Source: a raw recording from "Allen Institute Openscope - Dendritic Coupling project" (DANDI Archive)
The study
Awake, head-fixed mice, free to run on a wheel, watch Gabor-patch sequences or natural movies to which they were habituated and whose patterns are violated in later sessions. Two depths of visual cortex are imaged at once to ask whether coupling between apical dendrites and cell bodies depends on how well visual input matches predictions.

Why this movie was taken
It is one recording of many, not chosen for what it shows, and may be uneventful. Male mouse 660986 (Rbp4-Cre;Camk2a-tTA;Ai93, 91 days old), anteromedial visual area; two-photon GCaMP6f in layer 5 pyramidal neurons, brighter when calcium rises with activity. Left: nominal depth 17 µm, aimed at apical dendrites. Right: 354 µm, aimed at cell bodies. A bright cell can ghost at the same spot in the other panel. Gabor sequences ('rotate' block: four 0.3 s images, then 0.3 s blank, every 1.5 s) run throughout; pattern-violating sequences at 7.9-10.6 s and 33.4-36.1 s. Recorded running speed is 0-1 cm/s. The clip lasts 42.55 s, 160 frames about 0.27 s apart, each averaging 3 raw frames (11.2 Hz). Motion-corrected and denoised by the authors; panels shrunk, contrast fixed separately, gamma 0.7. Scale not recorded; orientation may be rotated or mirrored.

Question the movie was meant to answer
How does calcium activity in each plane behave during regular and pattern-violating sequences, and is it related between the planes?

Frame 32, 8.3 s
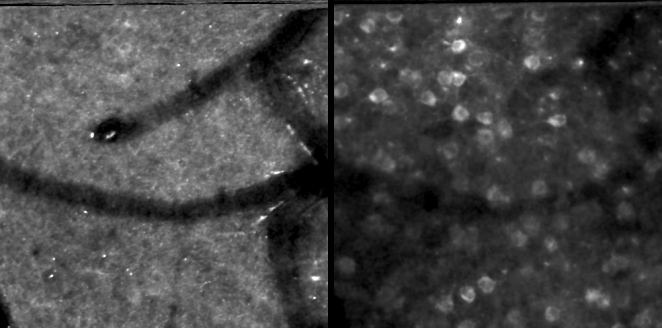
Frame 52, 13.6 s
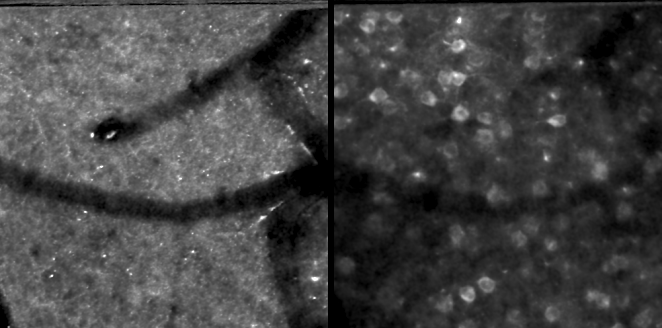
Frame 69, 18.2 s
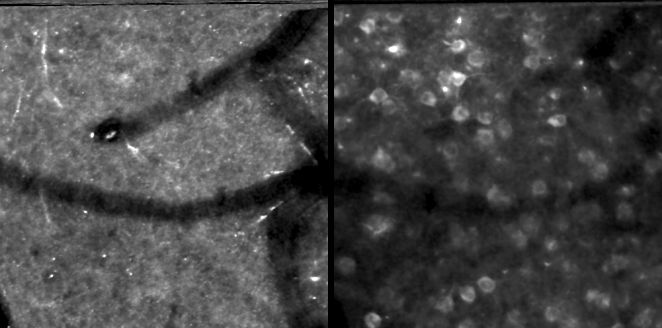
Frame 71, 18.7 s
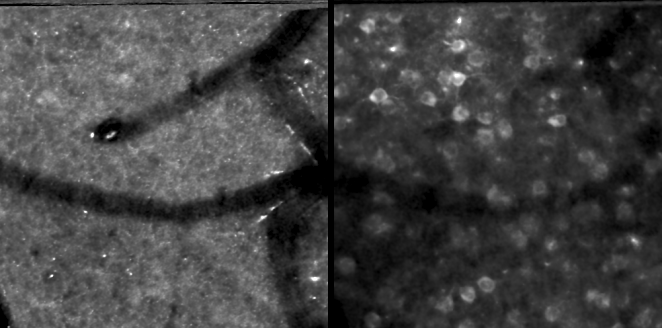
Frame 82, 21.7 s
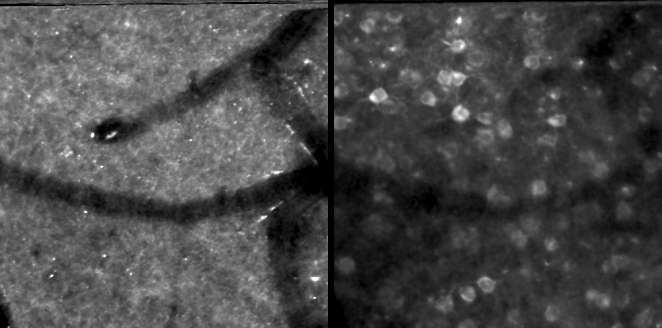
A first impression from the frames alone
One soma loads at the first sequence of both violating blocks and at neither second one. Seen: this soma brightens within about 0.4 s of both block onsets (8.3 and 33.7 s), more strongly the second time. It does not visibly reload at the second violating sequence of the second block, and its only other transient is weak (24.9 s, after a regular onset). Inference: it may prefer an orientation or first image used in those sequences, respond to a changed context that then adapts, or coincide by chance among dozens of cells over two trials. If only the fourth image breaks the pattern, the cell fired too early for surprise. An early onset response would then imply that the first images differ, or that something before the violation cued it.

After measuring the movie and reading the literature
One cell fires as both odd sequences begin
One of 128 measured spots in the deep layer, a single nerve cell, lit up most strongly just after each of two odd-pattern blocks began, probably before the odd picture appeared, but it did so at none of three block starts the next day, so picture preference or chance explains it better than surprise.

The test that would settle the cause, comparing violating with orientation-matched regular sequences over the whole session, could not be run: neither stimulus table nor full recording is available. What follows concerns one soma and two trials.

The sighting is real. A ring-shaped layer 5 soma brightens between 8.0 and 8.6 s and again, about twice as strongly, between 33.5 and 34.0 s: 2 of 2 block onsets, 0 of 2 second violating sequences, and one clear weaker response (24.9 s) in 24 regular ones. It holds for every ROI size and background correction tried. Motion, repeated frames and plane ghosting do not explain it. Three-frame averaging limits timing to 0.27 s, and the frame before each rise is flat, so processing did not create it.

In the published parent design only the fourth image of a violating sequence is odd, 0.9 s after onset, and mean orientation is redrawn for each sequence. If that holds here, which the record does not state, the cell rose and peaked before the odd image of that block. Surprise at that image is then excluded.

Is it selective for the block, or luck? Of 128 deep-plane regions, 1 has its two largest responses at exactly these sequences; 0.07 are expected, or 0.26 for any pairing of the two blocks. Two regions were active at both onsets against 0.2 expected (p = 0.015), which speaks against pure chance, but the second was also active in several regular sequences. Activity over all regions at the two onsets is raised (15 versus 7.3), not significantly once shared fluctuations are kept (p = 0.075). One other mouse gives a similar hint (p = 0.063); the other two Gabor movies do not.

The following day the same soma, matched at r = 0.94, was silent at 0 of 3 block onsets answered, and its early responses came in three regular sequences and one second violating one. In the three other Gabor movies 0 of 274 regions showed the pattern. The match is imperfect: the cell was dimmer and images may have been redrawn.

Ordinary image preference fits the early timing, but only 3 of 28 sequences drove the cell, and the population responses to those three were not alike, a weak test. The three rises share a phase (p = 0.04, or 0.13 with frame uncertainty). I therefore cannot separate unreliable image drive from coincidence and give each 42%.

The nearest paper opened, PMC10192216, already shows individual regions differing between regular and violating Gabor sequences. What is left is a two-trial pattern in one cell, of low interest.

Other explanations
1. Coincidence of spontaneous or arousal-related firing, plus selection: 42%. For: two trials, 128 ROIs, the 8.3 s event rides on general brightening of both planes. Against: the 33.7 s event does not; phase clustering p=0.04 (0.13 with frame uncertainty).
2. Orientation or A/B image preference: 42%. For: early phase, parent design. Against: 3 of 28 sequences, dissimilar population vectors. The needed test, orientation-matched regular sequences, cannot be run.
3. Response to the violating block itself (changed context, or first images that differ in this version of the task): 10%. For: 2 of 2 first sequences, 0 of 2 second ones; 15 ROI events at the two onsets versus 7.3 expected (p=0.004 independent shifts, 0.075 with synchrony kept); one other mouse 7 versus 2.8 (p=0.017, 0.063). Against: 0 of 3 onsets next day; the remaining two Gabor movies show 6 versus 6.5 and 1 versus 6.1.
4. Surprise at the fourth image: 2%. The rise precedes it if layout and onset times are as inferred.
5. Time-stamp error: 3%. Absolute stimulus alignment cannot be checked from pixels. Three-frame averaging blurs by at most 0.27 s, and the frames just before each rise are flat (-0.01, -0.03), so averaging or denoising did not visibly smear signal forward in time.
6. Motion, plane ghost, saturation or repeated frames: 1%.

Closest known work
Nearest: PMC10192216 (opened). Same: 1.5 s A-B-C-D-blank Gabor sequences, four random mean orientations, U only as fourth image, ROIs differing between consistent and inconsistent sequences. Differs: different dataset, and the passages read show no cell firing before U only in a block's first sequence. That single-cell pattern, 2 trials, is all that is left as new.
PMC10860604 (opened). Same: L5 somata and apical dendrites, many ROIs with selectivity for or against violating images, orientation decoding. Differs: primary visual cortex, many trials, contrast of D versus U rather than onset of A.
PMC9981605 (opened). Same: GCaMP6f, unexpected orientation raises gain of orientation-selective responses. Differs: V1 layer 2/3, rotating gratings, response to the unexpected image itself.
PMC10849505 (not opened, abstract): L2/3 V1 sequence learning and responses to omitted stimuli; different layer and task.

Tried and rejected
- Motion, duplicate frames, saturation: rejected.
- Ghost from the shallow plane: rejected; raw jumps are 589 and 1034 deep against 200 and 115 shallow (the first shallow value includes general brightening), and the deep signal is soma-shaped.
- ROI size or annulus subtraction: all 12 settings keep both peaks and no reload.
- General block-onset response: suggestive only (15 versus 7.3; p=0.004 independent, 0.075 with synchrony). Other movies: p=0.636, 0.017, 1.0 independent; 0.516, 0.063, 0.881 with synchrony.
- Locking of the population to the 1.5 s cycle: absent here (0.75 against neighbouring-period median 3.36); higher than the median but below the maximum in the other three Gabor movies.
- Residual 1.5 s rhythm of the soma without its two big events: stronger than all but 0.5% of tested periods, but the 24.9 s transient was included, so it is not independent evidence.
- Grouping sequences by orientation from population vectors: negative but insensitive.
- Natural movies, same soma (r=0.92): one transient near 4.3 s, uninformative.

